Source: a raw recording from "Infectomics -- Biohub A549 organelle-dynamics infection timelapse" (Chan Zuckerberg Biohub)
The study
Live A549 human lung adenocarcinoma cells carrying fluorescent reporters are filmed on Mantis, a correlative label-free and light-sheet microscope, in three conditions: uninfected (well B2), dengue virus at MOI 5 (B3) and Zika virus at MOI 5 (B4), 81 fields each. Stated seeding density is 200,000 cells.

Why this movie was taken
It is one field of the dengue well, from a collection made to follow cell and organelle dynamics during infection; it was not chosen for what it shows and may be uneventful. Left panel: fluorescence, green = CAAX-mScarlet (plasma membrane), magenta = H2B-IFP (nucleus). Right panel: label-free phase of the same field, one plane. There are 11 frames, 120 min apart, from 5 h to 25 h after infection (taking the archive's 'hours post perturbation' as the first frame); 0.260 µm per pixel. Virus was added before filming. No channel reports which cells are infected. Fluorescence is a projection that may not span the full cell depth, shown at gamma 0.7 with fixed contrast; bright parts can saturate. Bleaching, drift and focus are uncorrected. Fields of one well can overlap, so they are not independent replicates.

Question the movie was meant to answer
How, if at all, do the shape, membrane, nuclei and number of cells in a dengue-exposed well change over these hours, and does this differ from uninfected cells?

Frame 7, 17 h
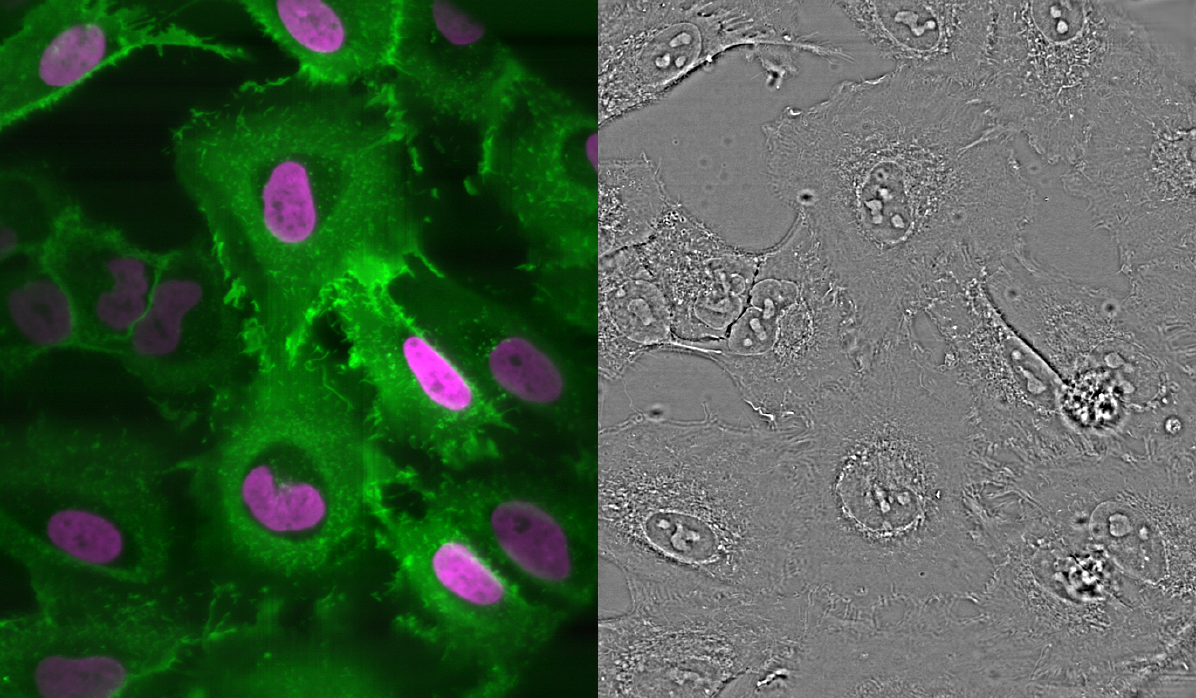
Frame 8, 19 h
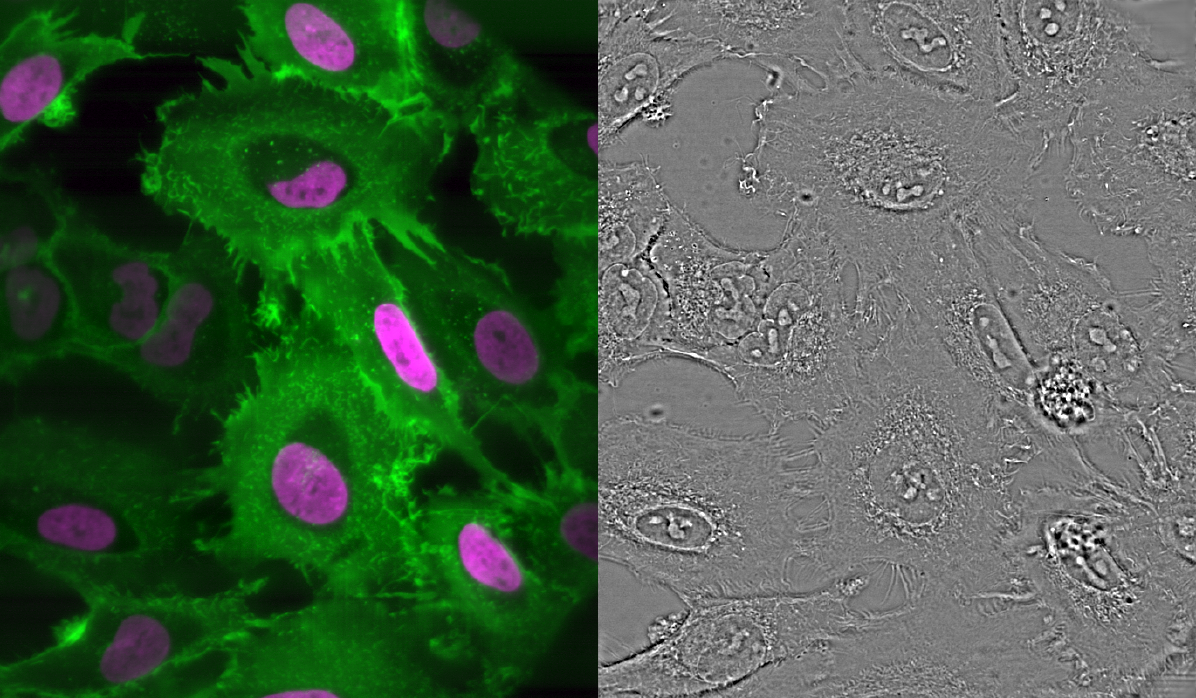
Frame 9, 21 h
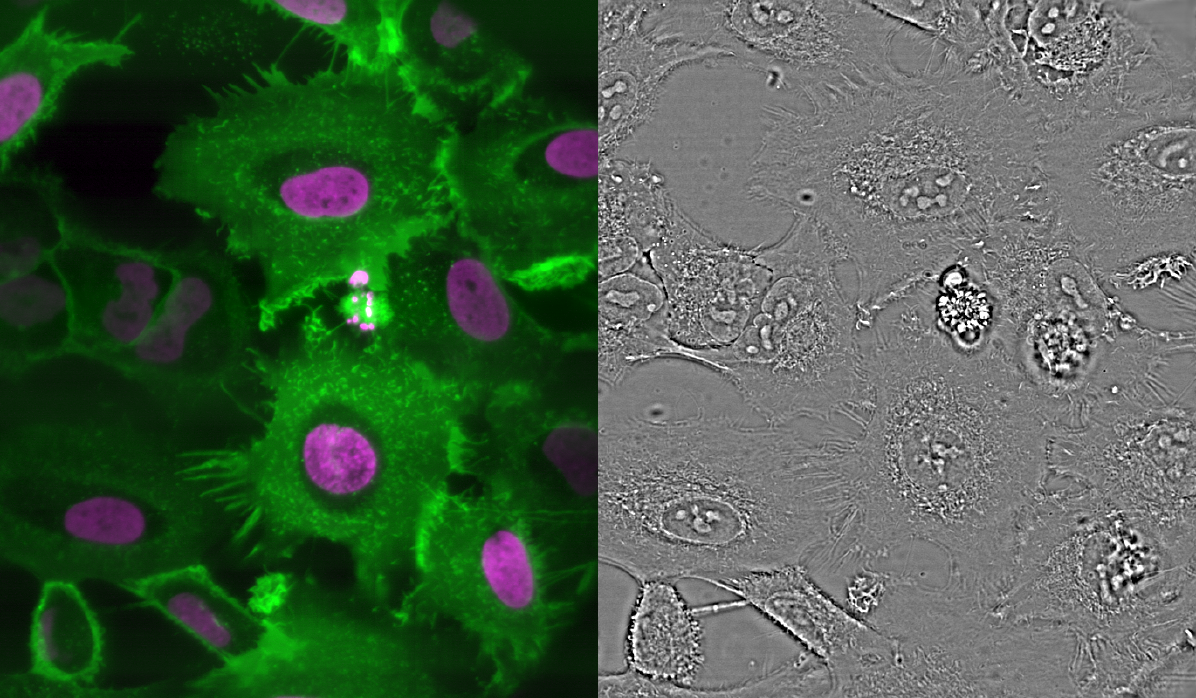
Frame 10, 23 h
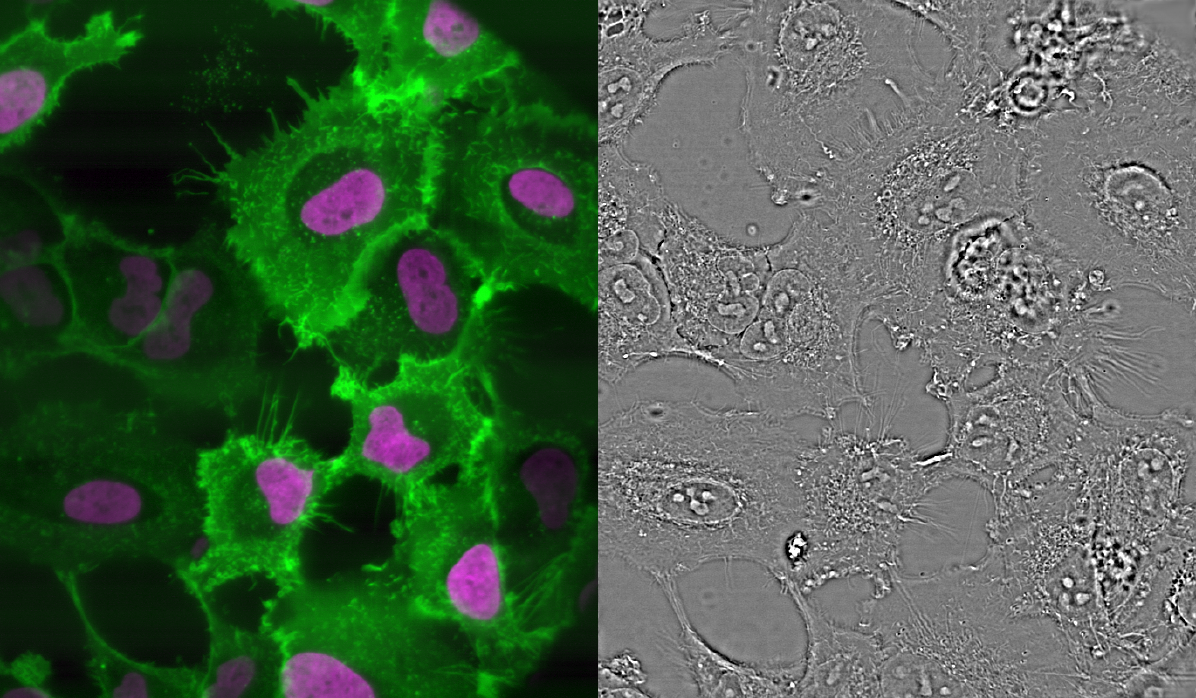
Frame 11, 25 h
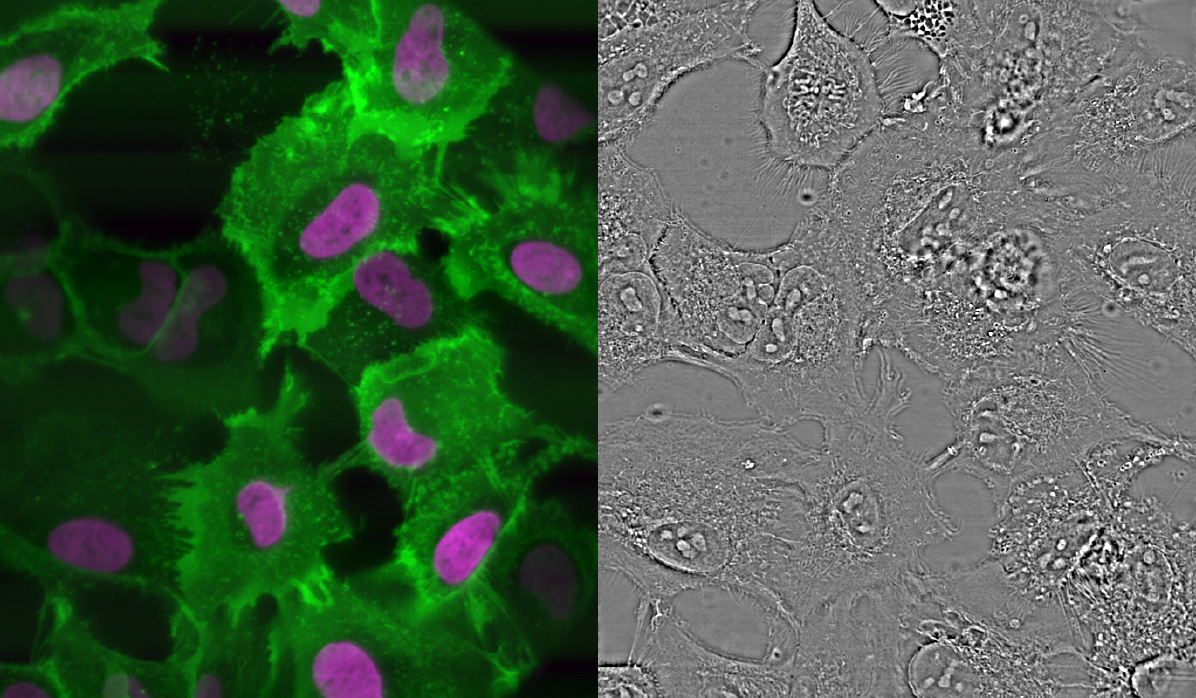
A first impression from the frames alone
Daughter cells joined by an H2B-positive chromatin bridge that fades as they crawl apart. Seen: at 21 h the mother's nucleus is round with coarse H2B. At 23 h two smaller nuclei sit on its ground, joined by a thin H2B thread inside a CAAX-rich bridge, and the left nucleus is drawn to a point. At 25 h the daughters have spread, the thread is faint and broken-looking, and the left nucleus is still pointed. Known: trapped chromatin can delay abscission, and traction can stretch or break bridges. Inference: respreading may supply the force that thins the bridge. Either A549 chromosomal instability or infection stress could be the origin. The same nucleus was deeply notched at 17 h, so earlier nuclear strain is a speculative contributor.

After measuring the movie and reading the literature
Two sister nuclei joined by a DNA thread
After one cell divided in the dengue-exposed well, a thin strand of histone-labelled chromatin joined its two daughter nuclei and looked fainter two hours later as they moved apart; a longer-lasting strand of the same kind in an uninfected well shows that infection is not needed for it.

What could not be tested comes first. There is no infection label, no depth stack, no second DNA or envelope marker and no force perturbation, and divisions were not counted. The cause of the bridge, the cause of its thinning and any effect of dengue on bridge frequency are therefore open.

What is seen is one event. A flat cell in the dengue-exposed well has a round nucleus with coarse chromatin at 21 h. At 23 h two nuclei flank its site, joined by a beaded histone-labelled thread that exceeds every matched background path and is raised along its whole length. At 25 h the nuclei are 23.8 µm apart instead of 13.4 µm, the left one still has a drawn-out tip, and the thread is dimmer by about two thirds while the nuclei lost 12% and 26%.

Three results weaken the 25 h frame. The thread no longer exceeds the strongest background paths. It is close to background beside the left nucleus. Some membrane signal enters the histone channel in other movies, and by the fitted slope this could supply part of the 25 h signal, though not the 23 h peak. In addition, summed daughter signal exceeds the mother's, so the projection does not conserve signal and the fading is a direction and not an amount. Projection could also hide a gap or a depth change. The thread may or may not have parted.

The best reading is a chromatin bridge carried into interphase. Nearest known work (PMC7347108) followed induced bridges: a median life of about 10 h, lengthening with migration, nucleosome loss on stretch and breakage by actomyosin force. Bridge-linked nuclei are known to be deformed under tension. Thinning by respreading fits, but was not tested.

The dengue link has no support. Clear bridges occur in 1 of 2 dengue, 1 of 3 uninfected and 0 of 1 Zika fields. The uninfected one is seen at most frames from 9 to 23 h, with tear-drop nuclei; at 17 h only stubs show, so its continuity there is inferred. At 25 h those nuclei touch, apparently within one cell outline, one case only. One uninfected event shows that infection is not required; it does not show equal rates.

The earlier notch is uninformative: it had gone by 19 h, and a notched neighbour had not divided when filming ended.

The record has no paper and does not mention bridges. What remains new is a spontaneous example in A549 reporter cells, so interest is low.

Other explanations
1. Membrane bleed-through, projection overlap or debris as the whole thread: about 5%. Against at 23 h: a sharp H2B peak far above the estimated bleed-through, spanning nucleus to nucleus. For: membrane-like red fibres exist elsewhere, and the 25 h signal is weak enough to be partly this (about 30% that it contributes appreciably at 25 h).
2. Infection raising bridge formation in this cell: about 8%. No infection label, one event, and an uninfected bridge exists. Zika-exposed neural progenitors show more abnormal mitoses and a DENV-4 abstract reports DNA damage, so not excluded; untested.
3. The 17 h notch as a cause: about 3%. It resolved by 19 h; a notched neighbour did not divide, so one case each way and no test.
4. Bleaching, focus or projection depth as the main cause of the fading: about 20%. The daughters fell 12% and 26%, less than the thread, but thread focus cannot be checked.
5. Thread already broken at 25 h: about 25%. Weak stretch by the left nucleus, but its tip is still drawn out.
6. Light or reporter stress as the source: possible, shared by all wells, untested.

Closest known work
Nearest: PMC7347108 (opened at passages): live imaging of induced chromosome bridges in interphase. Same: persist for hours after mitosis, lengthen as daughters migrate, lose histone signal on stretch; actomyosin force breaks them. Differs: induced bridges, RPE-1 among the lines, GFP-BAF, much longer bridges. Left as new here: only a spontaneous, uninduced example in reporter A549 cells, with no new mechanism.
PMC12528419 (opened at passages): bridge-linked nuclei are under tension and deformed, through LINC. Same: deformed nuclei at the bridge. Differs: molecular perturbations tested.
PMC8160109 (opened at passages): review; abscission delay, actin patches, binucleation after unresolved bridges.
PMC6258172 (opened at passages): dicentric chromosomes persist through mitosis as bridges.
PMC5180086 (opened at passages): Zika in neural progenitors, H2B live imaging, lagging chromosomes and micronuclei; other virus and cells, no bridges in the passages returned.
PMC13462168 (opened, word search only; abstract): DENV-4 DNA damage; no match for bridge, micronucleus or A549 in the short text available.
PMC6359495 (opened, word search): nothing on bridges or A549 returned.
PMC10509460 and PMC4718638 (not opened; abstracts): dye- and light-induced anaphase bridges; bridges rarely break in anaphase.

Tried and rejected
- Bleed-through as the whole 23 h thread: rejected on size; as part of the 25 h signal: not excluded.
- Drift: below 1 px.
- Background-path null: exceeded at 23 h; not beyond its maximum at 25 h.
- H2B-positive body below left at 23 h as a micronucleus: coincides with a phase-dark granule; read as debris, not counted.
- Notch as cause: no support.
- Zika dumbbell nucleus at 17-25 h: broad neck, not counted. Zika tail at 19 h: no partner, not counted.
- Dengue B_3_008004 at 15-21 h: thread on one nucleus, no partner, not counted.
- Bridge rate per division: not measured.
- Corrected from my first draft: I had written that bright membrane leaves almost no red trace; other movies show some.

